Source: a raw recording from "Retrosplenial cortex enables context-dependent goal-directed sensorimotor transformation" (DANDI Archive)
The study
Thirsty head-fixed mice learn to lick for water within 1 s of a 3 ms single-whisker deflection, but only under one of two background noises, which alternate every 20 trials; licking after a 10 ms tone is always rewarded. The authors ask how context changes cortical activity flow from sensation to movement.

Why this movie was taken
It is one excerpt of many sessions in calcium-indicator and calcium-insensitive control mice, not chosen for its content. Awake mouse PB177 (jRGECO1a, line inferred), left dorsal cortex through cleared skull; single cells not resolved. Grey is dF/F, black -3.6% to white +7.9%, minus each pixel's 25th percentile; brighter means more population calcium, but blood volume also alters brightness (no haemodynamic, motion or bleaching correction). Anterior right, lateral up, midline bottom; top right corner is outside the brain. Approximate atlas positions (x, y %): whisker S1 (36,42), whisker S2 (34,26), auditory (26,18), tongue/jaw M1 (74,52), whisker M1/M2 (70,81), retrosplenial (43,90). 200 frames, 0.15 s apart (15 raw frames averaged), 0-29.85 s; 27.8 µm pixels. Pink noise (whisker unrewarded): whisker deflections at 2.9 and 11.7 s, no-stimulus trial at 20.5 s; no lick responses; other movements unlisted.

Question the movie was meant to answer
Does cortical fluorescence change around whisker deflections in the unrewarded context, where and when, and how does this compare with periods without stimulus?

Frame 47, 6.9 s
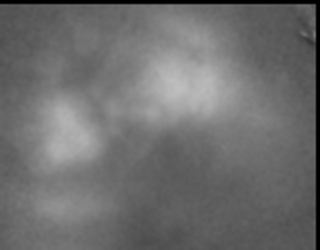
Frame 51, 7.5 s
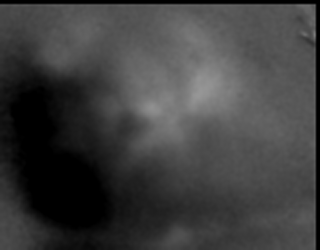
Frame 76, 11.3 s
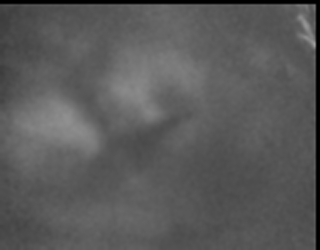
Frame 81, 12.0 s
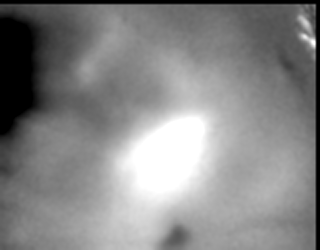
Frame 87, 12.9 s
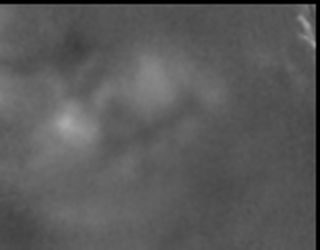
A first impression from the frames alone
The deepest cortical lows and the limb bursts fall in opposite states of an accidental motion gauge. Seen in sampled frames: the edge structure alternates over seconds between bright and near-invisible. It is faint or much reduced at the paired orofacial lows (5.1, 14.4, 18.5, 26.9-27.2 s) and near the posterior drops (7.5, 26.25 s). It is bright or changing at the limb and trunk events (12.0, 16.2, 22.4, 24.5 s). Established: quiet wakefulness favours large synchronous fluctuations, and movement changes cortical state. Inference: deep lows may be off-periods of a still animal, and limb bursts the active state. This would weaken motion as the cause of the lows and explain why the two event types rarely mix. Shallower lows at 10.2 and 23.3 s occur with bright edges, so only the deepest lows fit. Pixel baseline choice could also make the edge look faint.

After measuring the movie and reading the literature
Limb-cortex bursts accompany edge jumps; lows show no rule
In 19 of 23 bursts across four half-minute movies of mouse brain activity, the limb area brightened as a structure outside the brain changed, as movement would cause, but deep dark patches did not reliably fall in one opposite state.

The first reader proposed that deep cortical lows and limb-area bursts belong to opposite states of an accidental motion gauge, a branching structure beyond the anterolateral edge of the brain. The test that could settle it, a whole session with body video, cannot be run here, and the tests that can be run do not support the half about lows.

The gauge itself is useful. One pattern carries most of its variance, and fine vessel-like detail in the brain predicts it in held-out segments (r=0.77), so it probably reflects slight displacement. But it passes through bright, invisible and dark, and invisible is merely its own 25th percentile. Faint does not mean still; change is the better sign of movement.

The limb half holds as coincidence. Five of 7 burst onsets here meet a top-decile edge change (chance 2.35, p=0.011), and 19 of 23 do so in four movies from three mice; in the tdTomato control 2 of 7 do, as chance would give. PB173, without a clear edge structure, gives 5 of 8 (p=0.06). The relation is to change more than to brightness: one burst comes with a falling edge, limb and edge levels correlate weakly (0.27; 0.08 after background), and 5 of 9 edge events here lack a limb burst. Movement activating limb cortex is the ordinary reading, but movement was not seen, and some displacement may add to the bursts.

The lows do not follow the rule. Of three deep orofacial episodes, two (5.0, 14.1 s) fall while the gauge is dropping and one (27 s) while it is steady and faint; chance gives this edge level often (p=0.26). Five of 9 posterior lows have a bright edge, and posterior-low frames have a higher edge than chance (p=0.016), although lower change (p=0.047). Low onsets meet edge changes in 3 of 17 cases, below chance but not significantly; in PB173 the tendency is reversed, 7 of 11 (p=0.11). Fluctuations are not reduced when the edge is active here.

The reader is right that displacement is a poor cause of the lows in this clip: gauge terms explain 3-10% of orofacial and posterior variance and leave them nearly as deep. They rise and fall faster than most control signals, but the single control movie has slow dips of 4% in one anterior region, so blood is not excluded there.

The source paper does not treat this in the passages read. Large, sometimes local fluctuations in quiet wakefulness are long known (PMC6331430). Low interest.

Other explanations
(a) State switch (lows in stillness, bursts in activity): lows half about 25%. For: 8 of 9 orofacial<-2% frames below the median edge; low onsets meet edge events less often than chance (3 of 17, each region n.s.). Against: three episodes, two on a falling gauge, posterior lows at a bright edge. Fast fluctuations are not smaller when the edge is active here (orofacial A 1.11 vs 1.26, p=0.23; orofacial B 0.58 vs 0.52) and go both ways elsewhere (smaller in PB185 orofacial A, larger in PB176 in all three regions).
(b) Displacement makes the lows: about 7%. Against: regression, no edge-change excess at lows, smooth area-shaped patches. For: 5.0 and 14.1 s overlap a moving gauge.
(c) Blood volume makes the lows: about 10%. For: no haemodynamic correction, slow -4% dip in control. Against: single-frame onset and rebound.
(d) Baseline choice makes the edge look faint: true by construction, and it undermines reading faint as still.
(e) Burst light scattered to the edge: about 5%. Nearby unstructured background steps only -0.05 to 0.34% at the main bursts while the edge steps 0.7 to 2.2%, and the edge falls at 18.75 s.
(f) Displacement itself creates the limb bursts: about 10%. The gauge explains 30% of limb variance and removing it lowers the 12.0 s burst from 7.1 to 2.1 and abolishes the 22.35 s one (4.7 to -0.3); expected also if movement drives both, so regression cannot separate them. The tdTomato limb region changes little (maximum 1.9%), which argues against.

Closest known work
Nearest opened: PMC6331430 (passages), review of cortical states of wakefulness: quiet immobility has large slow fluctuations, movement replaces them with smaller faster ones, and deactivated states can be local in quiet wakefulness. Same idea as the reader's inference; differs in using electrophysiology with measured movement. Left as new: only the use of edge flicker as a crude gauge, a method remark, not biology. PMC13313688 (source, opened): same data, question not addressed. Abstract only: PMC11136495 (pan-cortical imaging aligned to spontaneous behaviour), PMC8253780 (barrel-cortex correlations fall in whisking), PMC12119086 (haemodynamic contamination measured with GFP).

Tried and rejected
First edge trace subtracted a cortical strip that itself darkened at the lows, falsely making the edge look bright; replaced by a local plane-subtracted trace. Median-split counts (1 vs 8) looked persuasive but rest on three episodes. Reduced fluctuation during edge activity: not found here. Event test added at checking. The high-pass brain map (r=0.77) is partly calcium-contaminated. Could not be run: whole-session rates (the reader's refutation test), body/face/pupil video, rigid shift in pixels (needs raw fluorescence, not baseline-subtracted dF/F). PROCESSING: averaging 15 raw frames cannot create the timing match but blurs order within 150 ms; the 25th-percentile baseline sets which edge state looks faint and shifts all levels; floor clipping hides the lowest values; a 30 s excerpt gives only three deep orofacial episodes, so apparent state preference could be excerpting alone.

